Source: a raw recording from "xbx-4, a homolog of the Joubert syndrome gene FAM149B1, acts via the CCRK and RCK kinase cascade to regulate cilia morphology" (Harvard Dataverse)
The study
The authors film GFP-tagged XBX-4, the worm homolog of the Joubert syndrome protein FAM149B1, in sensory cilia of live wild-type and dyf-18 mutant worms. DYF-18 is the worm CCRK kinase. The deposit holds movies, kymographs and particle velocity measurements for amphid, phasmid and AWA cilia.

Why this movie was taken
It is one of many recordings made for kymographs of XBX-4 in the two genotypes. All deposited recordings are included, also those filed as not moving or discarded, so movement should not be assumed. This one shows the tail of a dyf-18 mutant at the phasmid cilia. Grey is XBX-4::GFP (488 nm), expressed from the xbx-4 promoter (promoter and tag order inferred from the file name). Dendrites and tissue autofluorescence may also appear; nothing is labelled in the frames. Single plane, 512 x 512 px, 0.133 µm per pixel, 214 frames 0.301 s apart, 0 to 64.1 s. No stimulus is recorded; age, immobilisation and orientation are unknown. Smoothed, fixed contrast with gamma 0.5, bright spots may clip, no bleach correction. The stack was probably motion-aligned: shifting black edges and whole-image jumps or rotations can be artefacts.

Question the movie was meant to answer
Where is XBX-4::GFP in phasmid cilia without normal DYF-18, and do any particles move along them, in which direction and how fast?

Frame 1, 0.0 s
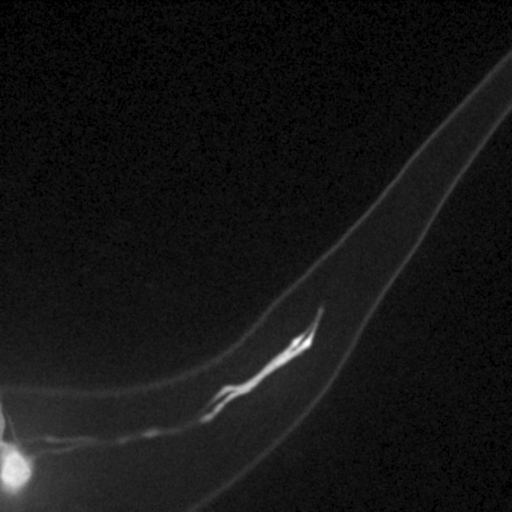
The phasmid neurons PHA and PHB sense chemicals with paired cilia in the tail. Each soma, in the lumbar ganglion, sends a thin dendrite rearward to a cilium about 8 µm long (PMC11043347). In wild-type phasmid cilia, kinesin-II and OSM-3 carry intraflagellar transport (IFT) trains outward at roughly 0.7 to 1.3 µm/s, and dynein returns them. In other studies loss of DYF-18/CCRK or the MAK-related kinase DYF-5 elongates cilia, partly through IFT and axonemal microtubule stability (PMC9391949). The recording asks whether XBX-4 still enters cilia and travels along them without normal DYF-18; 0.3 s sampling should resolve IFT-speed tracks.

At the start, XBX-4::GFP fills a soma, with part of a second beside it, and is faint in the proximal dendrites except for a few varicosities. It is concentrated much more in two closely bundled processes about 18 µm long, which end in paired swellings. A thin process leaves each swelling, and the two merge into one fine extension reaching about 6 µm toward the tail tip. Wild-type recordings show the same order: paired swellings, then thin processes converging on one tapered tip about 7 µm away. The swellings are therefore probably the ciliary bases, the extension the cilia, and the bright bundle overfilled distal dendrite. XBX-4 probably reaches the cilia but is dim in them; whether it moves cannot be judged from one frame.

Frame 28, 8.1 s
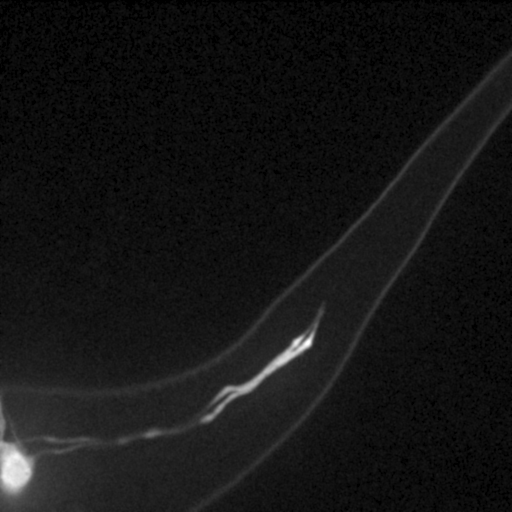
The XBX-4::GFP pool in these dyf-18 phasmid endings looks largely static over these 8 s. A train at wild-type IFT speed would cover about 6–10 µm in this time, yet no discrete particle can be followed along the bundled dendrites or the cilia beyond them. The distal swellings keep their bright accumulations, as expected if they are ciliary bases holding a reserve of protein, and the dendritic varicosities stay put, so they behave more like local pools than cargo in transit. Much of the protein is probably retained or slowly exchanging. Faint trains could still be hidden in the signal.

At the very end of the interval the soma and dendrites sharpen abruptly: between two frames the largest varicosity brightens by about 15% while the proximal part of the bundle dims slightly. Protein could not redistribute over tens of micrometres in 0.3 s, so this is a step in focus. The cilia reach equally far before and after, about 6 µm beyond the swelling, so they neither grow nor shrink.

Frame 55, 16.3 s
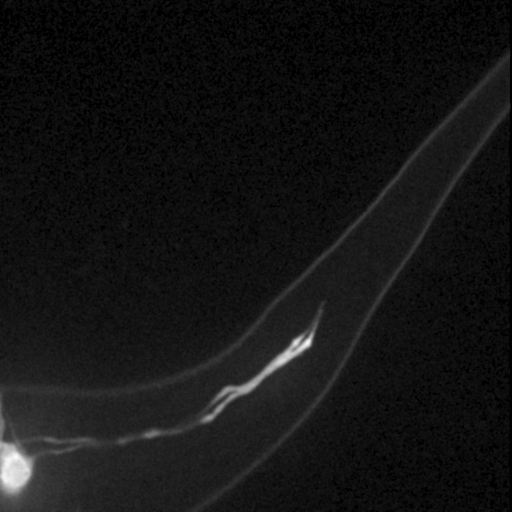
XBX-4::GFP remains in the same steady distribution in this dyf-18 mutant. The paired swellings, the bundled processes and the dendritic varicosities keep their positions and approximate brightness, and no bright spot shifts progressively along the processes or out into the thin extension. The extension is the most informative place to look, because it probably contains the cilia and its signal is sparse. An IFT-speed particle would cross its roughly 6 µm in about 5–9 s, yet only weak, flicker-sized variation appears near its tip. Large, bright XBX-4 trains are therefore unlikely there, though small or dim ones could be missed. A steady pool could be anchored, or could be exchanging by diffusion with entry and exit balanced.

The extension keeps its length, so the cilia show no net growth or shortening. In the soma, a slightly dimmer centre within a brighter rim probably marks the nucleus surrounded by XBX-4-rich cytoplasm; its clearer outline also fits a small focus change rather than redistribution of the protein.

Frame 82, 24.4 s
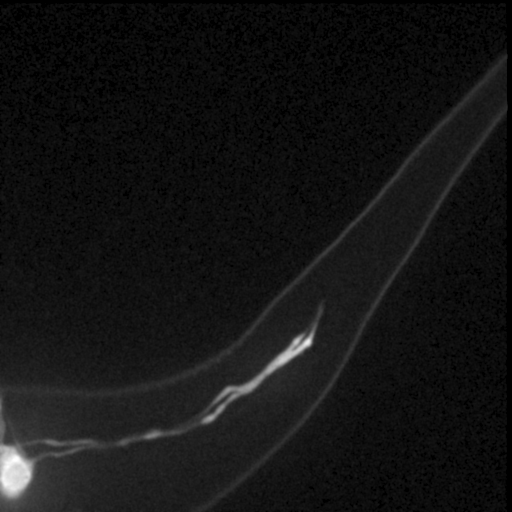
The dyf-18 phasmid neurons still hold XBX-4::GFP in a stationary pattern. The bundled processes, their distal swellings and the thin extension keep their shape, and the two main dendritic varicosities stay at the same places along their dendrite, with no particle progressing between them. The proximal half of the bundle fades by roughly a fifth while the largest varicosity brightens by about 15%, with nothing travelling between them; a slow change of focus explains such opposite trends better than transport. Persistence across a third interval strengthens the case for a long-lived pool, but still cannot separate anchored protein from balanced exchange or dim IFT.

Between about 20.5 and 22.5 s the soma and proximal dendrites shift together by roughly 0.4 µm relative to the distal processes, and the nearby body outline shifts too. This is probably slight tail bending or residual rotation from image alignment, not neuronal migration or cargo transport. In the soma, the dimmer oval is now better defined inside its bright rim, supporting the nuclear interpretation. XBX-4 therefore appears enriched in the cytoplasm, although out-of-focus cytoplasmic light prevents judging how much is in the nucleus; the sharper boundary probably reflects focus, not nuclear export.

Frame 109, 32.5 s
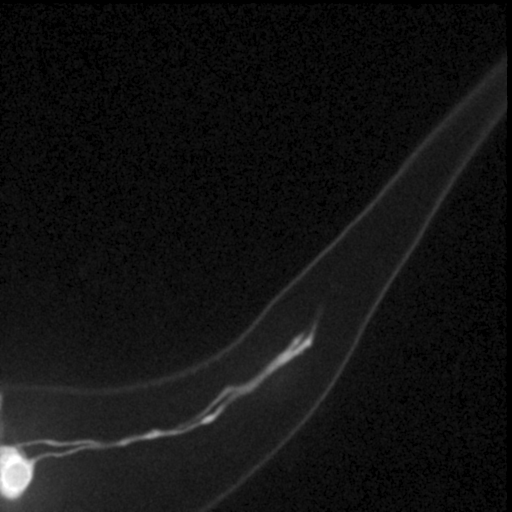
The dyf-18 phasmid neurons show no transport of XBX-4::GFP that can be followed in this interval either. The dendritic varicosities and the swelling at the proximal end of the bundled processes stay in place, and no spot advances from them.

The balance of signal changes abruptly, in three steps between about 24.7 and 28 s, then holds. The soma rim and proximal dendrites become brighter and sharper, the largest varicosity by about two thirds, while the proximal half of the bundle falls to about half and the distal endings and thin extension also dim. In the last and largest step, within 0.3 s, the varicosity gains nearly a fifth as the distal bundle loses a fifth. This cannot be XBX-4 returning to the soma: no front crosses the roughly 40 µm between them, and even diffusion over that distance would probably take minutes. The focal plane must have jumped toward the dendrites' depth, perhaps by refocusing. The extension's weaker tip therefore does not show ciliary shortening, and dim particles there are now harder to exclude.

The sharper view separates two dendrites: one leaves the bright soma, the other passes its shoulder, probably from the neighbouring cell, as expected for a PHA–PHB pair.

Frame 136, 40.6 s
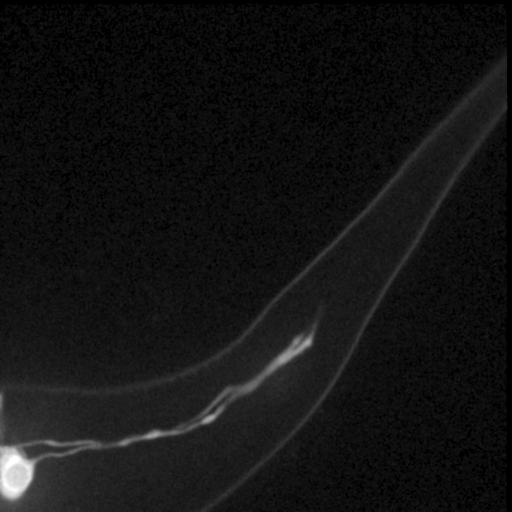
The dyf-18 phasmid neurons again keep XBX-4::GFP where it was. The dendritic varicosities, the proximal swelling and the splayed distal endings hold their places, and no spot travels between them or into the extension. A wild-type-speed train would have moved 6–10 µm over this interval. Bright, sustained transport is therefore still unsupported, although dim trains inside the dense bundle could escape notice.

The soma's cytoplasmic rim is now slightly dimmer, by a few percent, while its nuclear outline stays in place. The bundled dendrites fade by about 8% over the same time, and no part of the neuron brightens in return, so this gives no sign of XBX-4 leaving the soma for the cilia. Bleaching, perhaps with slight defocus, is the likelier cause: the fading is gradual and shared, unlike the earlier jumps, in which soma and bundle changed in opposite directions. Retention and balanced exchange both remain possible; separating them would need photobleaching recovery.

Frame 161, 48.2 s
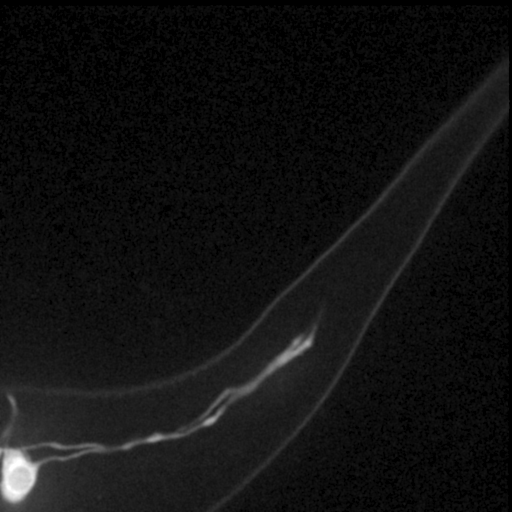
The proximal tail of this dyf-18 mutant moves slightly rearward, while XBX-4::GFP keeps its distribution along the phasmid processes. The soma, proximal dendrites and their varicosities shift together by roughly half a micrometre, mostly after about 44 s, and the nearby body outline moves too. The distal bundle stays nearly fixed. Shared displacement points to slight bending or residual alignment error, not varicosity transport. No spot separates from the varicosities or crosses into the extension, so XBX-4 still behaves as a stationary pool.

The shift brings into view a curved XBX-4::GFP-positive process running from beside the soma toward the body wall. Its signal already lay at the edge of view, so it was uncovered rather than grown; it may be an axon or another ciliated neuron's neurite. Some of the earlier fading beside the soma may therefore have been this process slipping out of view. The upper dendrite now appears to continue past the soma's shoulder, supporting its origin in a neighbouring cell.

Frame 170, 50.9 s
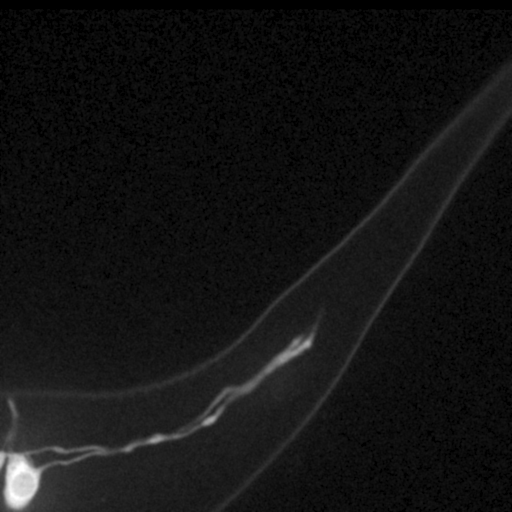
The proximal tail of this dyf-18 mutant keeps shifting, now faster: the soma moves roughly 1 µm rearward and sideways in under 3 s, with the body wall and curved process following. Displacement shrinks along the dendrites, is only slight at the varicosities and is nearly absent at the distal bundle. This gradient fits gentle bending or slight local compression of the tail, perhaps from muscle activity, or imperfect alignment that holds the bundle still. Small varicosity shifts therefore cannot count as transport.

The shift brings more of the neighbouring XBX-4::GFP-positive cell into view, with a dark gap separating it from the soma. The upper dendrite runs over the soma's shoulder toward this neighbour, further supporting two separate neurons, probably PHA and PHB.

A wild-type-speed train would travel about 2–3.5 µm in this interval, yet no spot advances along the processes or the extension. XBX-4 still looks like a stationary pool, with dim transport not excluded.

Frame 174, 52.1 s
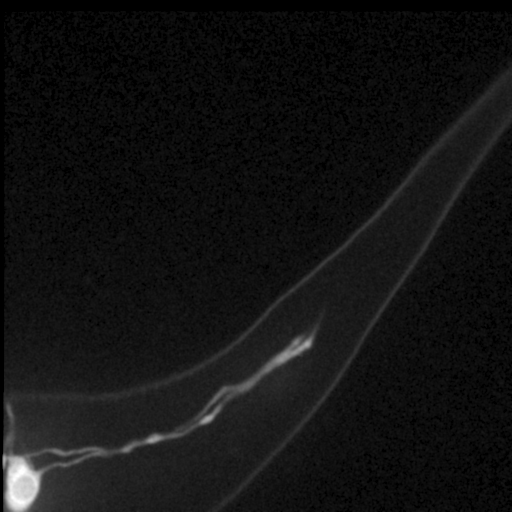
The proximal tail of this dyf-18 mutant is still deforming, but the direction has changed. The soma now moves mainly sideways by about half a micrometre, as does the body wall beside it. The curved process, the dendritic varicosities and the proximal swelling slip a few tenths of a micrometre headward, mostly late in the interval. The distal bundle again stays put. Continued small bending of the tail is a plausible cause. Frame realignment also contributes, since the image edge moves inward and trims the view of the neighbouring cell.

The headward slip could be mistaken for slow retrograde transport of XBX-4, but separate structures share it and no varicosity moves along its dendrite. A kymograph would need to follow the moving dendrite to avoid recording this as slanted tracks.

An IFT train would cover only about 1–1.5 µm here, so this interval is a weak test. No spot enters or leaves the extension, and the XBX-4::GFP pool still looks stationary.

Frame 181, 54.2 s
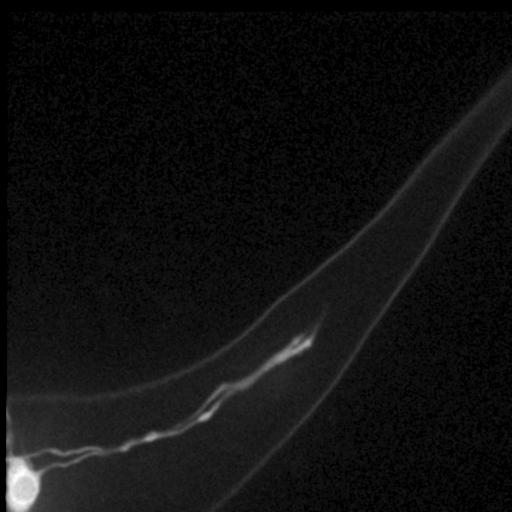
The middle of the tail keeps slipping headward in this dyf-18 mutant, while XBX-4::GFP stays where it was within the neurons. The dendritic varicosities and the proximal swelling shift together by roughly 0.4 µm, yet the soma barely moves and the splayed distal endings stay nearly fixed. The dendrites are therefore probably slackening slightly near the soma while the bundled processes stretch by two to three percent, as expected if they deform with the surrounding tissue. Motion out of the focal plane or alignment error could contribute. The shared displacement again argues against retrograde transport of the varicosities.

The moving image border now cuts off the last sliver of the neighbouring cell and trims the curved process, which stays visible along the edge; neither is retracting. A very faint thread rises again from the soma's shoulder, where one was visible during the first 25 s before the focus jumped, so it is probably the same neurite returning to focus rather than new growth.

A wild-type-speed train would cover about 1.5–2.7 µm here, but no spot advances along the bundle or extension. The visible XBX-4 still behaves as a stationary pool.

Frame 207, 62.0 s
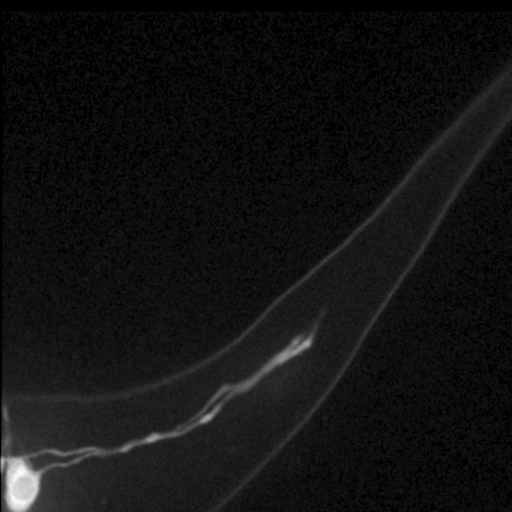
The dyf-18 phasmid neurons keep XBX-4::GFP in the same stationary pool while the tail settles. The dendritic varicosities and proximal swelling move back tailward together by roughly 0.2–0.3 µm, partly reversing their earlier headward slip, while the soma and splayed distal endings barely move. This partial return fits elastic relaxation of gently deformed tissue or changing alignment error. It is shared by separate structures, so it is not anterograde transport.

The neighbouring cell's edge and the full width of the curved process come back into view as the image border shifts outward, confirming that neither had retracted. The upper dendrite again meets this neighbour across the soma's shoulder, as expected if it belongs to the second neuron.

A wild-type-speed train would cover about 5–10 µm here, enough to cross the probable cilia, yet none can be followed. After 62 s, bright, sustained XBX-4 transport has little support; dim trains and diffusive exchange remain possible.

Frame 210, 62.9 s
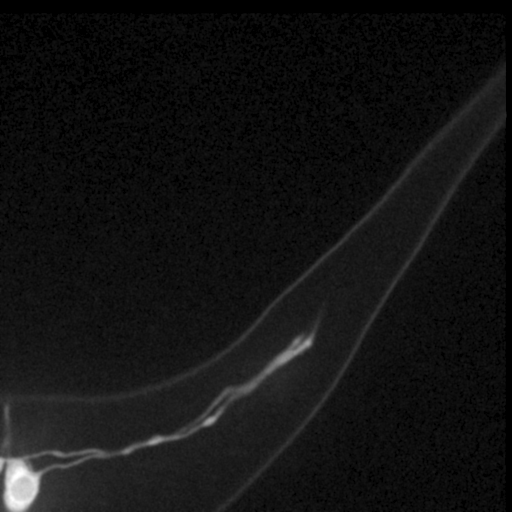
The middle of the tail springs further tailward in this dyf-18 mutant, carrying the phasmid processes with it. The dendritic varicosities, the proximal swelling and the nearby bend in the bundle move together by roughly 0.4–0.6 µm, while the soma and splayed distal endings barely move. With the earlier partial return, this undoes much of the headward slip, which fits elastic recoil of gently bent tissue. The image border shows that alignment is also correcting fresh whole-animal movement, so incomplete correction may contribute.

The speed matters here: about 0.5 µm/s outward comes close to slow IFT, so an uncorrected kymograph could record this as anterograde XBX-4 transport. The varicosities keep their spacing, however, and none moves along its dendrite. A wild-type-speed train would cover only about 0.6–1.2 µm here, making this a weak test, but no spot leaves the stationary pool. The two strands separate more clearly just proximal to the swelling, probably through a small focus change.

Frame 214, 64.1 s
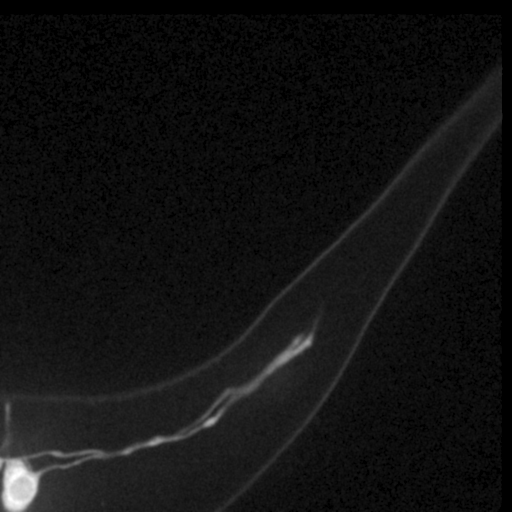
The recoil in this dyf-18 mutant has nearly stopped along the phasmid processes, where the dendritic varicosities and the proximal swelling creep only about 0.1–0.15 µm further tailward and the splayed endings hold position. The soma slips headward by a similarly small amount, roughly 0.15 µm, so the proximal dendrites are drawn out very slightly. The opposite motions of soma and varicosities over the last seconds fit passive deformation of the tail, with alignment error likely contributing, because the image border creeps inward at the same time.

A wild-type-speed train would cover only about 0.8–1.6 µm here, and no spot leaves the pool or enters the extension. By the end, XBX-4::GFP is still in the soma, dendritic varicosities, bundled distal dendrites and swellings, and faintly in the probable cilia, so without normal DYF-18 it probably still reaches the endings. No directed particle could be followed, so no direction or speed can be given. Dim trains remain possible, and one tail, partly out of focus, cannot show that this stationary pool results from losing DYF-18.

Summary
Phasmid neurons make XBX-4 in their somata and must deliver it along dendrites tens of micrometres long to reach their cilia. Known IFT then uses kinesins to carry cargo outward and dynein to return it, while DYF-18 and DYF-5 help control cilium length and motor behaviour. In this dyf-18 mutant, XBX-4::GFP occupies a soma, dendritic varicosities and two brightly filled, bundled processes that end in paired swellings, from which thin processes converge on one extension about 6 µm long. Wild-type recordings show the same swellings and tapered tip, so the swellings are probably ciliary bases, the extension the cilia and the bundle distal dendrite. That distribution persists from 0 to 64.1 s. The soma's cytoplasmic rim around a dimmer nucleus is clear from about 24 s. Abrupt steps at about 8 s and between 24.7 and 28 s, with dendrites brightening as the distal bundle dims, are focus jumps, not protein moving; slow fading around them fits bleaching. Between about 44 and 64 s the proximal tail and dendrites shift by up to about 1 µm, go partly back and settle, while the distal endings stay nearly fixed. Shared displacement indicates passive tissue deformation plus alignment error, not transport. The XBX-4 pool could be anchored or in balanced exchange.

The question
The movie answers this partly. XBX-4::GFP is visible in somata, dendrites, probable ciliary bases and, faintly, probable cilia throughout (0.0, 24.4, 48.2 and 64.1 s), so normal DYF-18 is probably not essential for it to reach the endings. Without a ciliary-base marker, the boundary between dendrite and cilium remains inferred from shape. No particle could be followed along the bundle or into the extension. In two wild-type recordings, signal fluctuations along the cilia travel outward at about 1.0 µm/s. The same analysis gives only a weak outward tendency in this extension, no greater than in background beside it, and none in the distal bundle, so neither direction nor speed can be given. Regularly spaced simulated trains carrying about a tenth of the local signal were readily detected, so frequent trains of that size are unlikely; rarer or dimmer ones remain possible. Focus favours the cilia only before about 25 s, and motion from 44 to 64 s could create false kymograph tracks.

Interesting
1. XBX-4 is bright along about 18 µm of bundled process before the swellings but dim beyond them: 3 µm into the extension it is roughly a tenth of the swelling's signal, against about half in two wild-type recordings. The extension (about 6 µm) is no longer than the wild-type ones (about 7 µm), so overlong cilia are not supported here; overfilled dendritic endings with poor ciliary entry are possible. Two other dyf-18 recordings lack such a bright long bundle and have brighter cilia, so this may be peculiar to the animal, its expression level or focus. Confidence is low to moderate. Transition-zone and axonemal markers in wild type, mutant and rescued worms would test it.

2. Dendritic varicosities keep their places along the dendrite for 64 s while deforming with it. They could be stalled cargo, local stores or simply wider dendrite. Stationarity is fairly certain; their nature is not. A cytosolic fluorescent protein would test for added volume, vesicle and microtubule markers would test identity, and photobleaching recovery would measure exchange.

3. XBX-4 appears lower in the soma's nucleus than in its cytoplasm (24.4–64.1 s), perhaps through nuclear exclusion or cytoplasmic binding. Confidence is moderate for the pattern, low for the mechanism. Confocal stacks with a nuclear marker, comparing free GFP and wild type, would test whether it is specific and DYF-18-dependent.

